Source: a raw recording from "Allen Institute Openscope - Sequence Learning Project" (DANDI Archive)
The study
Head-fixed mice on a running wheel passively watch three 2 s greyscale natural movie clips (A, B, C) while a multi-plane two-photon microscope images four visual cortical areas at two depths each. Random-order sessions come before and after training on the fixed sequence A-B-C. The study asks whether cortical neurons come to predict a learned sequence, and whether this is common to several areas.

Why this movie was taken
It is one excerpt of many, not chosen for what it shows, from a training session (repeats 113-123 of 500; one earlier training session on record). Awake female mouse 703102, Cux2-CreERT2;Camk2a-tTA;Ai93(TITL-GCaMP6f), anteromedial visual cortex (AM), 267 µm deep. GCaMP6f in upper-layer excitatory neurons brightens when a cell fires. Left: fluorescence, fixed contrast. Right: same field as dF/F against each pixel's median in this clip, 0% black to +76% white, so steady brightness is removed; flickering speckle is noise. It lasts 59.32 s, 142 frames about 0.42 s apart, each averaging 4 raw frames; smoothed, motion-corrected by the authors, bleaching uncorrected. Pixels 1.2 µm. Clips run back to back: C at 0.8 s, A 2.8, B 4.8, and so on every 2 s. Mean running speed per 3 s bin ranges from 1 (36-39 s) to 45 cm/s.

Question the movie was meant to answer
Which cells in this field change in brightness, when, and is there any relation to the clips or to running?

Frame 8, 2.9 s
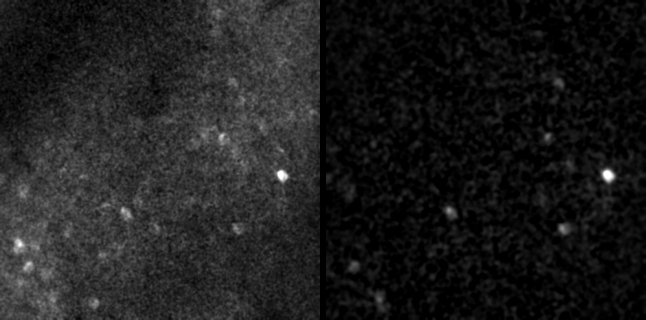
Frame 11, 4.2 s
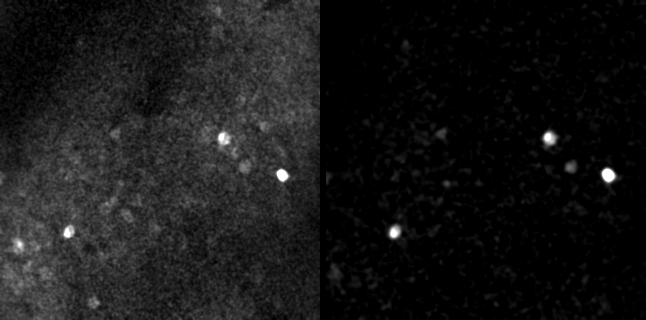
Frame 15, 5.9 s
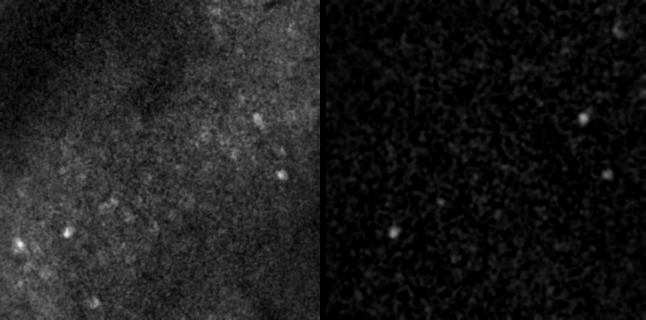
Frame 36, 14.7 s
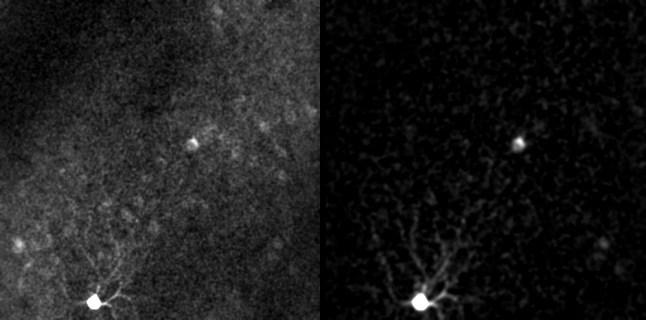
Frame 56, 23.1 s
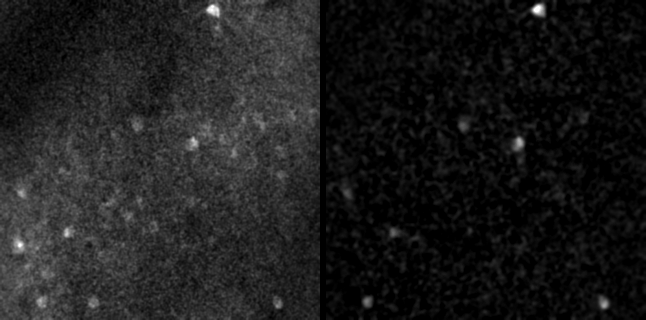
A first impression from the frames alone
One neuron saturates and fills its dendrites with calcium once, and its soma stays bright for about 4 s. Seen: the cell is modest at 13.9 s. It is saturated by 14.3 s with a branching tree lit around it; the branches are dark by 16.4 s, but the soma is still bright at 18.5 s and faint at 20.2 s. Neighbours stay quiet, and no discharge of this size recurs in the sheets. Known: one short burst reported by GCaMP6f should fade in about a second, and thin dendrites clear calcium faster than somata. Inference: a very intense burst, probably with dendritic calcium entry, followed by continued spiking or slow clearance. This could be a plateau-like event that changes the cell's later tuning, or abnormal excitability in this genotype. It comes about 0.5 s before A starts, and whether that timing matters is unknown.

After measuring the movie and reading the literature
One neuron's giant burst lights its whole tree
A mouse visual-cortex neuron gave one very large calcium event that lit its branches for about one and a half seconds and its cell body for about seven, and four other cells in this dataset also lit their branches with the cell body and lost the branch signal first.

What cannot be tested comes first: these files hold no spikes or voltage, frames are 0.42 s averages, and one large event in 59 s cannot show a change in tuning. The mechanism below is inferred.

Most of the time this neuron, near the lower edge of the anteromedial field, is almost silent. At 13.9 s it begins to brighten, and one frame later its soma is off the top of the display and its branches are drawn out around it. The field as a whole does not change. Averaging or motion correction could not draw one cell's tree, although display clipping does flatten the top.

Soma and branches rise together but part on the way down. Branch fluorescence stays level for three frames, then falls with a time constant of 0.5 s and is gone by 16.4 s. The soma, estimated from unclipped edge pixels, peaks at a dF/F near 2 and falls with a time constant of about 2 s, reaching baseline near 22 s. The branch signal vanishes while the soma is still at about two thirds of its estimated peak, so detection threshold is not the reason.

The observation stands; its exceptional reading does not fare as well. I looked for the same pattern wherever branches were visible in the other movies and found it in four more cells and eight more events, in 4 of 5 movies, covering three mice in all. Two of those four cells were measured, two only seen. The V1 movie did not show it. The animals in those movies were standing still.

The slow soma is less general. The comparison cells I measured decay in roughly a second, and in this movie only two other cells reach 1.1 to 1.9 s. The decay also has an early shoulder, and comparison events show somatic re-rises. So the long tail may reflect weaker continued firing as easily as slow clearance or a saturated indicator.

A dying cell is very unlikely: resting brightness is the same afterwards, and registration puts a normal-looking cell there 7 and 13 days later, with one ordinary transient. Epileptiform activity, reported in one of seven mice of this genotype, is population-wide and frequent; this was one cell, once.

The best reading is a burst of about a second whose spikes invaded the tree. The nearest opened paper reports that most layer 2/3 dendritic events are global with the soma, with differing decay times; a layer 5 visual-cortex study reports slower somatic kinetics. What remains is a large, slow example of a known kind. A dendritic plateau is not excluded, and no paper from this dataset was found.

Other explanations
1. Weaker firing continuing after 15.2 s (about 0.45 as a contributor to the tail). For: tau longer than most cells here, the shoulder, re-rises in the comparison events. Against: no visible re-rise in this cell. Persistent firing in L2/3 is shown in slices under muscarine, which is not this.

2. Regenerative dendritic plateau driving the burst (about 0.15). For: the tree is lit and level for 3 frames. Against: branches do not lead at this frame rate, and back-propagation suffices. Not excluded.

3. Genotype-linked epileptiform event (<0.03). Reported events are widespread and repeat at about 0.1-0.5 Hz; 1 of 7 mice of this genotype was affected. Here the field median is flat. Other planes were not available.

4. Dying or filled cell (<0.02). Baseline returns. Registration (r 0.52 and 0.54 against at most 0.26 more than 5 px away) places a normal-looking cell there 7 and 13 days later, with one small event (0.25) in one excerpt and none in the other. Identity is inferred from position.

5. Motion, focus or display artefact (<0.02). Clipping exaggerates the flat top but not the branches.

6. Clip- or running-driven. Onset is about 1.1 s into clip C. One small response (0.15) comes about 1.2 s into a later C; the others show nothing above noise. Untestable with one large event. The branch-lit events in 4 other movies occur at running speeds near 0.

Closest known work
PMC6821494, passages opened, a check: the nearest. Same: awake-mouse L2/3 pyramidal neurons; most dendritic transients are global with the soma, likely back-propagating spikes; decay times differ between soma and dendrites. Differs: motor cortex and a task; no single giant event in the passages read. Left as new: only one unusually large and slow example in area AM.

PMC6974354, passages opened, a check. Same: awake visual cortex, widespread soma-dendrite events, slower rise and decay in the soma; bursts can produce coupled events; coupling unaffected by running or stimulation. Differs: layer 5 of V1, apical tuft.

PMC5604087, passages opened, a check. Epileptiform events in related lines, 1/7 mice of this genotype. Differs: population-wide, frequent.

PMC13247236, passages opened, a check. Large plateau-like somatic events preceding new odour fields in CA1. Differs: hippocampus, tuning tested; here untested.

PMC11630621, passages opened, a check. L2/3 plateau and persistent firing in rat prefrontal slices under muscarine. Differs: in vitro, pharmacological.

PMC5504123, passages opened, a check. Basal-dendrite calcium from back-propagating spike trains in L5 slices.

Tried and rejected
- A first estimate of the clipped peak from soma-edge pixels fell below the clipped reading at frames 39-45, probably from branch and background pixels. Replaced by a template fit, which is still an estimate.
- A distal-branch region came out empty, so no soma-to-tip timing is reported.
- The branch mask in rec_16015768 includes a neighbouring cell (baseline sd 56), so apparent re-lighting at frames 98-101 is not claimed as dendritic; branch darkness in frames 94-97 there rests mainly on the images.
- The event catalogue misses or distorts some clipped events; used only for a rough rank.
- My draft favoured passive somatic clearance; the faster decay of the comparison cells and the fit shoulder made me leave this open.
- One planned search could not run because the limit was reached.

